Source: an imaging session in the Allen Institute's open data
# Cells that fire after the picture has gone: layer 2/3 of visual cortex in a running mouse

One neuron in this mouse's primary visual cortex prefers one photograph out of eight, yet does almost nothing while that photograph is on the screen. It starts about 200 ms after the screen has gone grey and stops when the photograph comes back. It fires in 53% of the grey gaps that follow its picture, and in 3% of those that follow the other seven.

It has company. Of the 63 cells here with a clear response to a particular picture, 28 do most of their firing after the picture has disappeared. Because the animal's job is to remember a picture across a grey gap, these cells look like the memory it needs. The rest of the session points to something humbler: probably a sensory after-effect, strong only while the mouse runs, with no sign that it helps the mouse decide.

## The circuit and the experiment

Excitatory cells in layer 2/3 of primary visual cortex combine input from layer 4 and the thalamus with local excitation, strong local inhibition and signals about the animal's own movement. They pass the result to higher visual areas. Here 230 of them, 175 µm deep, were imaged 31 times a second with the calcium indicator GCaMP6f, in a four-month-old female mouse.

For an hour, pictures flashed for 250 ms, separated by 500 ms of grey. One picture repeated until it changed to another, and a lick after a change earned water. About one flash in twenty-five was omitted. The mouse knew the eight pictures from 15 earlier sessions but had met omissions in only two. Grey screens came before and after the task, and ten showings of a 30-second film ended the session.

The mouse ran for 80% of the task, typically at about 40 cm/s, and braked to a halt to lick. It caught 77% of changes in the first 45 minutes and 25% in the last 15, when it began alternating between running and standing.

Two signals appear below. An "event" is a calcium transient in a cell body, probably a burst of spikes; weaker firing is missed. "Neuropil" is the pooled glow of the axons and dendrites between the cells. Neuropil responses began about 60 ms after each flash throughout the hour. A constant 2.49 Hz ripple, almost certainly from the equipment, was removed from the fluorescence. Spout contacts made at full running speed were unrelated to the flashes and are not counted as licks.

## A sparse code, spread out in time

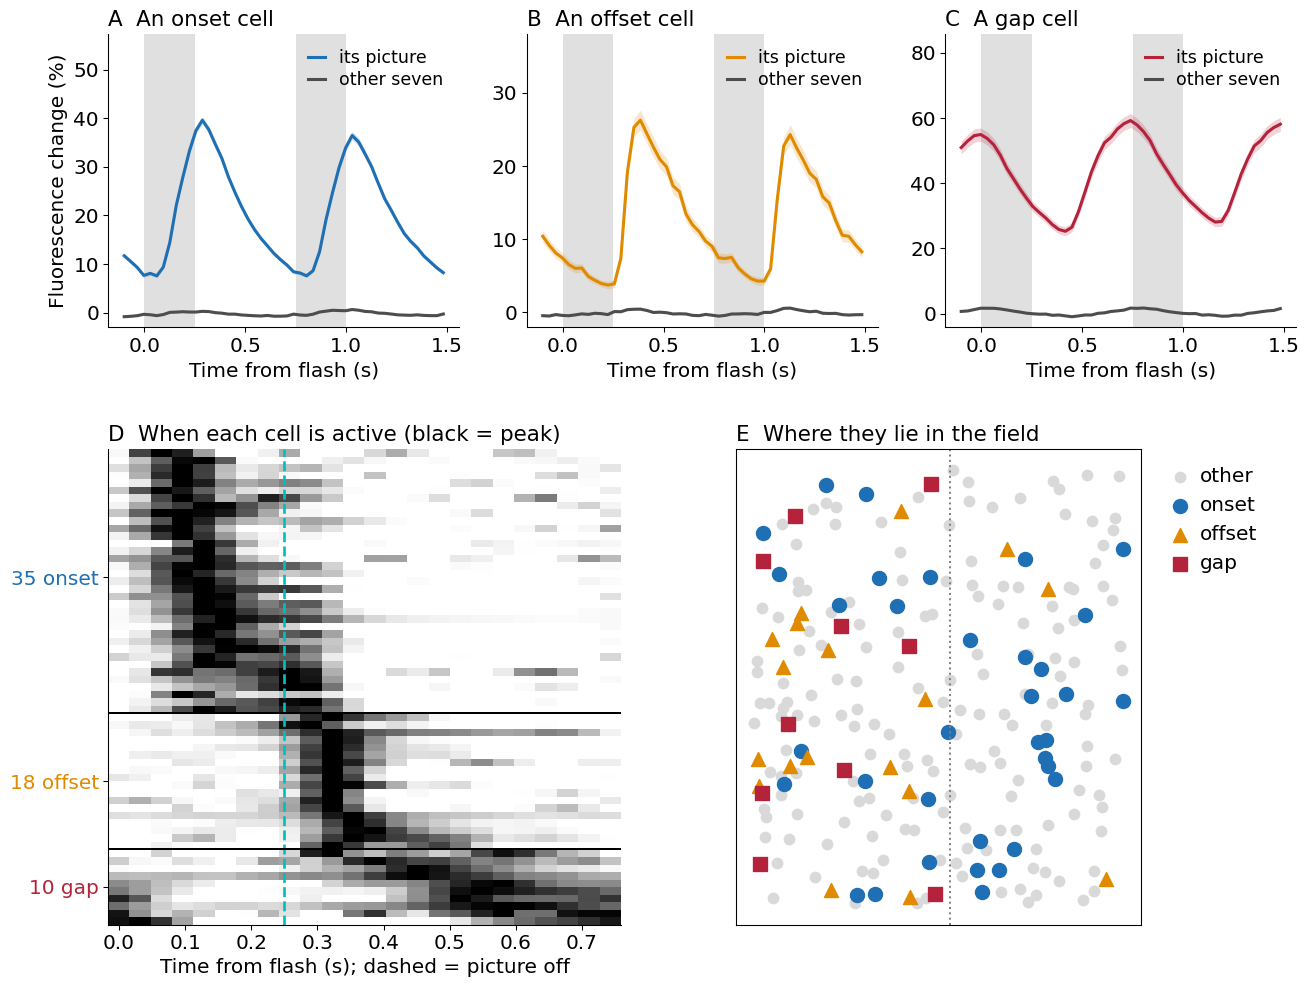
*A–C: three cells' average fluorescence, which rises during firing and then decays slowly; shading marks the flashes. D: the 63 clearly responding cells, ordered on half of the trials and shown on the other half. E: their positions.*

**Different cells report a picture's arrival, its departure and the interval that follows.** Ninety-seven cells (42%) distinguished among the repeated pictures better than shuffled labels allow, and 63 did so strongly enough to be timed. Thirty-five onset cells peaked at a median of 130 ms into the flash. Eighteen offset cells peaked about 70 ms after it ended, and their activity during the flash was typically only 3% of that after it. Ten gap cells were active late in the grey, peaking at a median of about 270 ms after the picture vanished. The groups shade into each other at their borders and need not be distinct cell types.

Most of these cells were sharply selective. The favourite picture was the same in two halves of the trials for 60 of the 63 cells, and the runner-up typically drew about a fifth of the response. Firing was also rare. A typical onset cell produced an event on one in ten flashes of its favourite, and a typical flash and its gap drew events from just two of the 230 cells.

A few cells therefore dominate. Ten supplied 45% of the summed event amplitude in the task, and one supplied 16% alone. That cell fired on two-thirds of the repeats of its picture and showed no fatigue: its response to the first flash was only 0.8 times its response to later ones. Another strong onset cell did the opposite, answering the first flash 3.9 times more strongly. The median for onset cells was 1.3.

Sparse responses to familiar pictures are known from this task (Garrett et al., 2020, eLife). The probable source of the offset responses is simple. When a dark patch of a photograph returns to grey, that part of the retina sees a brightening, and vice versa. A picture's removal is thus a second stimulus, roughly its negative, and should suit a different set of cells.

**The late cells favour one side of the field.** Twenty-five of the 28 offset and gap cells, including all ten gap cells, were scattered across one half of it. That half held 16 of the 35 onset cells and 52% of the remaining cells (late against onset cells, p = 0.0004). It was the dimmer half, so better visibility cannot explain the excess, although the bias only narrowly survived allowing for brightness. The neuropil leaned the same way, but weakly and not for every picture.

Mouse visual cortex contains patches that favour light or dark (Tring et al., 2022, Nature Communications), and the field may straddle such a border. It may instead be tilted in depth, or its two sides may view different parts of the photographs. The pattern was noticed after the fact, in one field, and its cause is a guess.

## A trace of the picture that depends on running

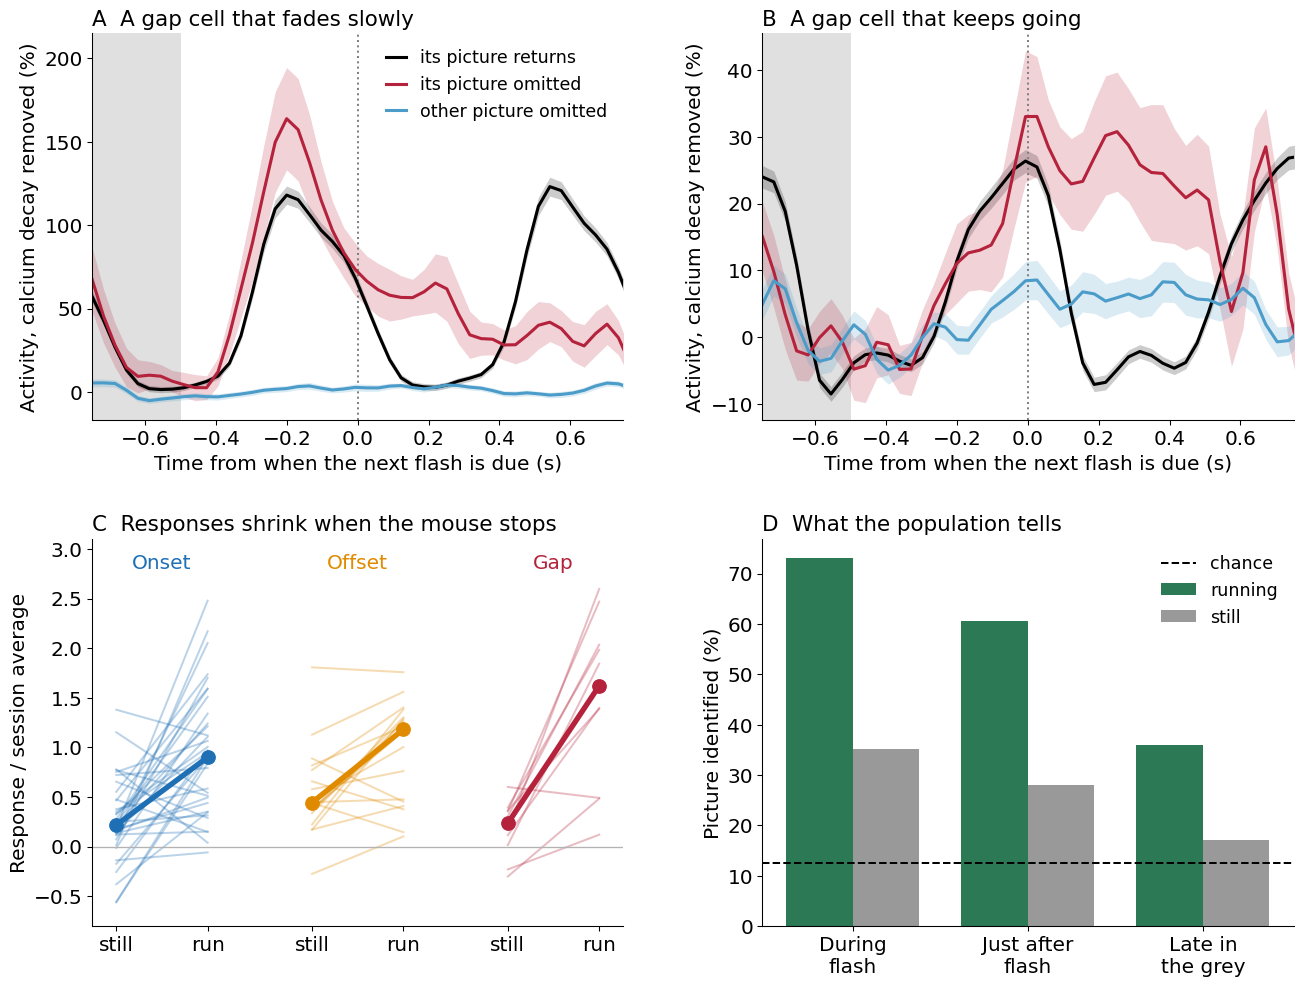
*A, B: two of the five gap cells that keep firing when a flash is omitted; shading marks the preceding flash. C: single cells and medians late in the session, away from licking. D: picture identity read from single held-out flashes across the task.*

**Gap cells carry the last picture through the grey, and about half keep firing until a flash stops them.** While the mouse ran, the population identified the picture on 73% of single flashes, against a chance level of 12.5%. In the last quarter-second of the gap it still did so on 36%, whereas shuffled labels never exceeded 15%. This trace was uneven, reaching about 60% for two pictures and 24–48% for the rest. The ten gap cells alone gave 32%, more than the other 220 cells together (23%). Lingering indicator cannot account for this, because gap cells begin new events during the grey, and events alone gave 34%.

Taken together, the gap cells fell to 4% of their late-gap activity when the favourite picture returned and to 14% when a different one appeared, a difference too small to trust. When the flash was omitted, they held 59% over the same interval. Five cells accounted for this persistence. The other five faded at about the same time with or without a flash.

The continued firing remained selective: the five persistent cells were each more active during omissions of their own picture than of the others. Some faded over the following second, and two kept going. Those two also fired readily on the plain grey screen after the task, at 6 and 12 events a minute, so part of their activity may simply be release from suppression by the flashes. Across the population the trace was faint one second after the picture had gone, with identification at about 22%.

Only six of the 230 cells produced significantly more events during omissions than during flashes, and three of them were gap cells. In the clearest gap cells the activity began well before the flash was due, so it needs no surprise signal to explain it. Electrical recordings in this task likewise found that visual cortical neurons ramp through omissions without marking the expected moment (Nitzan and Buzsáki, 2025, Science Advances). That study found no picture-specific omission responses among neurons tuned to a single picture. Gap cells could escape such a search, since the flash itself does not excite them.

The likeliest mechanism is a rebound. A picture would inhibit the cell or adapt its inputs, and the grey would then act as a slowly developing negative afterimage. A learned expectation of the picture is also possible, and unfamiliar pictures would be needed to tell the two apart.

**Stopping nearly erases the trace.** Late in the session the mouse both ran and stood without licking, which separates locomotion from reward. On stopping, the median onset cell fell from 0.90 to 0.22 of its session-average response, the median offset cell from 1.18 to 0.44, and the median gap cell from 1.62 to 0.24. The neuropil response fell by about 60%. Across the whole task, where most stops were for licking, identification of the picture during standing dropped to 35% in the flash and 17% late in the gap. The cell described at the start fired in 58% of its gaps during running and 2% during standing.

The pupil was 5% wider during running, and the eye shifted position. Allowing for both, and for elapsed time, left most of the effect in onset and gap cells but no reliable effect in offset cells. On the final grey screen, running did not raise the event rate (0.9 per cell per minute, against 1.3 when still). Running therefore seems to amplify visual drive. Such amplification is well known and is often attributed to VIP interneurons releasing excitatory cells from inhibition, although that account is incomplete (Pakan et al., 2016, eLife). In cells that so rarely manage a burst, a modest change in input could greatly alter how often they do.

This dependence can mimic learning. After a change, gap cells start at about a quarter of their usual activity and reach full strength by the sixth flash, as if building an expectation. But the mouse usually stops to drink after a change. When it ran on instead, nearly always because it had missed the change, the first three gaps already held full activity (1.3 ± 0.25 times the usual level). Even the brief halt for a mistaken lick cut gap activity by about 70%.

The mouse was running as every change arrived in the first 45 minutes, so the trace was available when needed. Yet it did not visibly help. Gap activity was higher before missed changes than before detected ones, a difference no longer significant once the outgoing picture was taken into account. Changes away from the two pictures with the strongest gap activity were caught least often, at 47% and 56%, against 71–94% for the rest.

## What precedes a lick

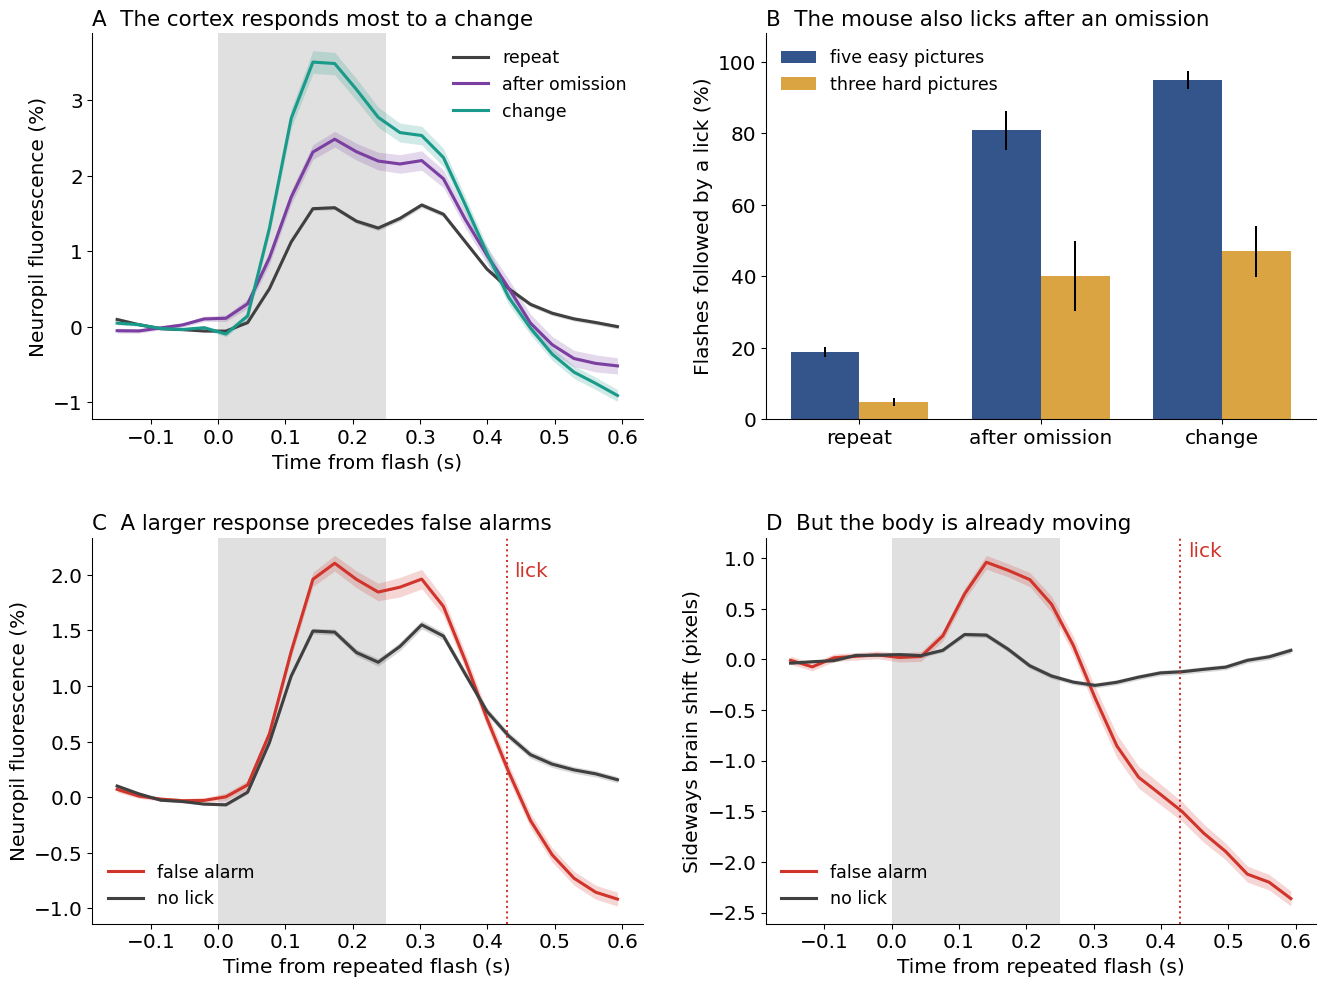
*A, B: cortical response and licking for three kinds of flash. C, D: repeated flashes with and without a mistaken lick. All come from the first 45 minutes, with the mouse running and at least three seconds past its last lick.*

**The cortex separates a change from an interruption better than the mouse does.** The mouse licked after 76% of 126 changes and 15% of 1,246 ordinary repeats. It almost never licked during an omission (1 of 60). Yet when the same picture returned after an omission, it licked on 68% of 77 occasions, and nearly as fast as for a real change (400 against 380 ms).

The cells treated these two flashes quite differently. In the first 170 ms, a change evoked 5.2 times the event activity of a repeat, whereas the returning picture evoked only 1.6 times as much. In the neuropil the factors were 2.4 and 1.5.

Licking after omissions is known, and it supports a model in which repetition weakens the synapses carrying the current picture, so that either a new picture or a pause yields a larger response (Hu et al., 2021, PLoS Computational Biology). The order of the responses here fits that model. So do the misses: their early neuropil response was about a third smaller than on detected changes. A single threshold on this patch's summed response does not fit, however. Among flashes with similar neuropil responses, the mouse licked to 21% of repeats, 70% of returning pictures and 68% of changes.

The picture itself mattered too. The mouse caught only 47% of changes to the three hardest pictures, picked out after the fact, and 95% of changes to the other five. The same three drew fewer licks after omissions (40% against 81%) and on ordinary repeats (5% against 19%), which suggests a standing reluctance to lick at them. What came before also counted. They were caught once in 15 tries after the two pictures with the strongest gap activity, and 22 times in 34 otherwise.

The hard pictures were not invisible to the cortex, since one was the favourite of the most active cell in the field. Across the eight pictures, average response size did not reliably track success, and the population identified the new picture on 77% of misses against 83% of hits. A reasonable guess is that later circuits weight the pictures unequally and also register the broken rhythm. This small patch may also be unrepresentative of the whole visual field.

**Mistaken licks follow a larger response, but movement begins just as early.** For the same repeated picture, the neuropil response at 80–170 ms was about a third larger when the mouse went on to lick. From the weakest fifth of responses to the strongest, the chance of a false alarm rose from 6.5% to 25%. The difference emerged at about 90 ms, well ahead of the slowing of the wheel at about 185 ms and the lick at 430 ms. Neuropil activity just before the flash predicted nothing, but the animal's pace did: false alarms followed 5% of repeats during its fastest running and 15–20% at its ordinary speed.

It is tempting to conclude that a chance surge in visual cortex fooled the mouse. But on those same trials the brain began shifting sideways under the microscope, also at about 90 ms, presumably as the animal braced to stop. On a scale where 0.5 is chance and 1 is perfect, this tiny movement predicted the lick at 0.69 and the neuropil at 0.68. After allowing for movement, running speed, pupil and gaze, the neuropil kept 0.60 (p < 0.001). The cell bodies showed no more than stray neuropil glow could account for, and neither discrete events nor the onset cells had a reliable effect.

The signal before a false alarm is therefore diffuse, and it is not concentrated in the cells that best identify the picture. It could be a shared fluctuation in sensory gain, incoming motor signals, or residual movement in depth. Its timing suggests that this practised mouse, when already inclined to lick, starts to act on the first wave of visual activity, before the offset cells have answered that flash.

## The quiet majority

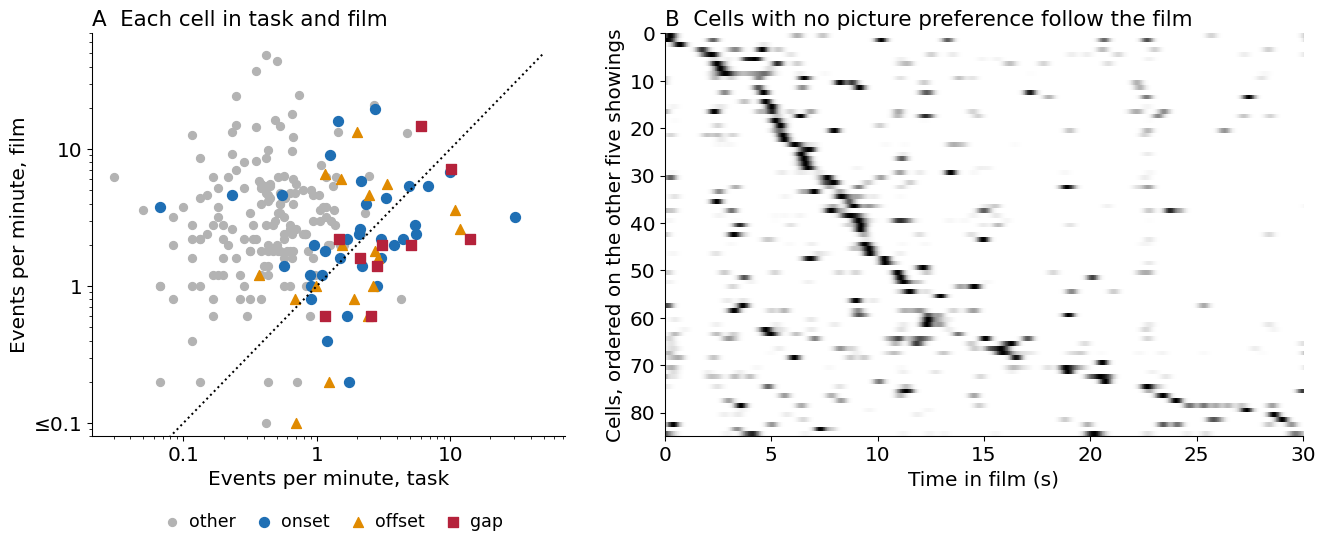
*A: event rates of all cells; the dotted line marks equal rates. B: responses of 85 cells that had no preference among the repeated task pictures, ordered on five showings of the film and shown on the other five, each scaled to its own peak.*

**Most cells with no favourite picture still respond to a film.** Two-thirds of the cells produced less than one event a minute during the task. The film raised the median rate from 0.6 to 2.6 events a minute, and 193 of the 230 cells became more active. Of the 133 cells with no preference among the repeated pictures, 85 fired at reproducible moments in the film. A cell's rate in the task said nothing about its rate in the film (rank correlation 0.03), although cells silent in both would mostly have gone undetected.

Running does not explain the increase: during running alone, the mean rate was 4.9 events a minute in the film and 1.8 late in the task. The pupil was 13% wider in the film, so arousal may contribute. Slow drift is too small: the rate on a grey screen rose over the session, but only from 0.3 to 1.1 just before the film. The film offers motion and hundreds of different frames, so it probably meets the narrow requirements of many more cells. Familiarity may additionally have damped responses to the eight pictures, which one session cannot test.

This patch of cortex emerges as a large pool of narrowly tuned cells, of which any one picture recruits a handful. Some of these report the picture and others its aftermath, and both are much stronger while the animal runs. The aftermath contains some of the information the task requires, but nothing in this session shows that the mouse uses it.

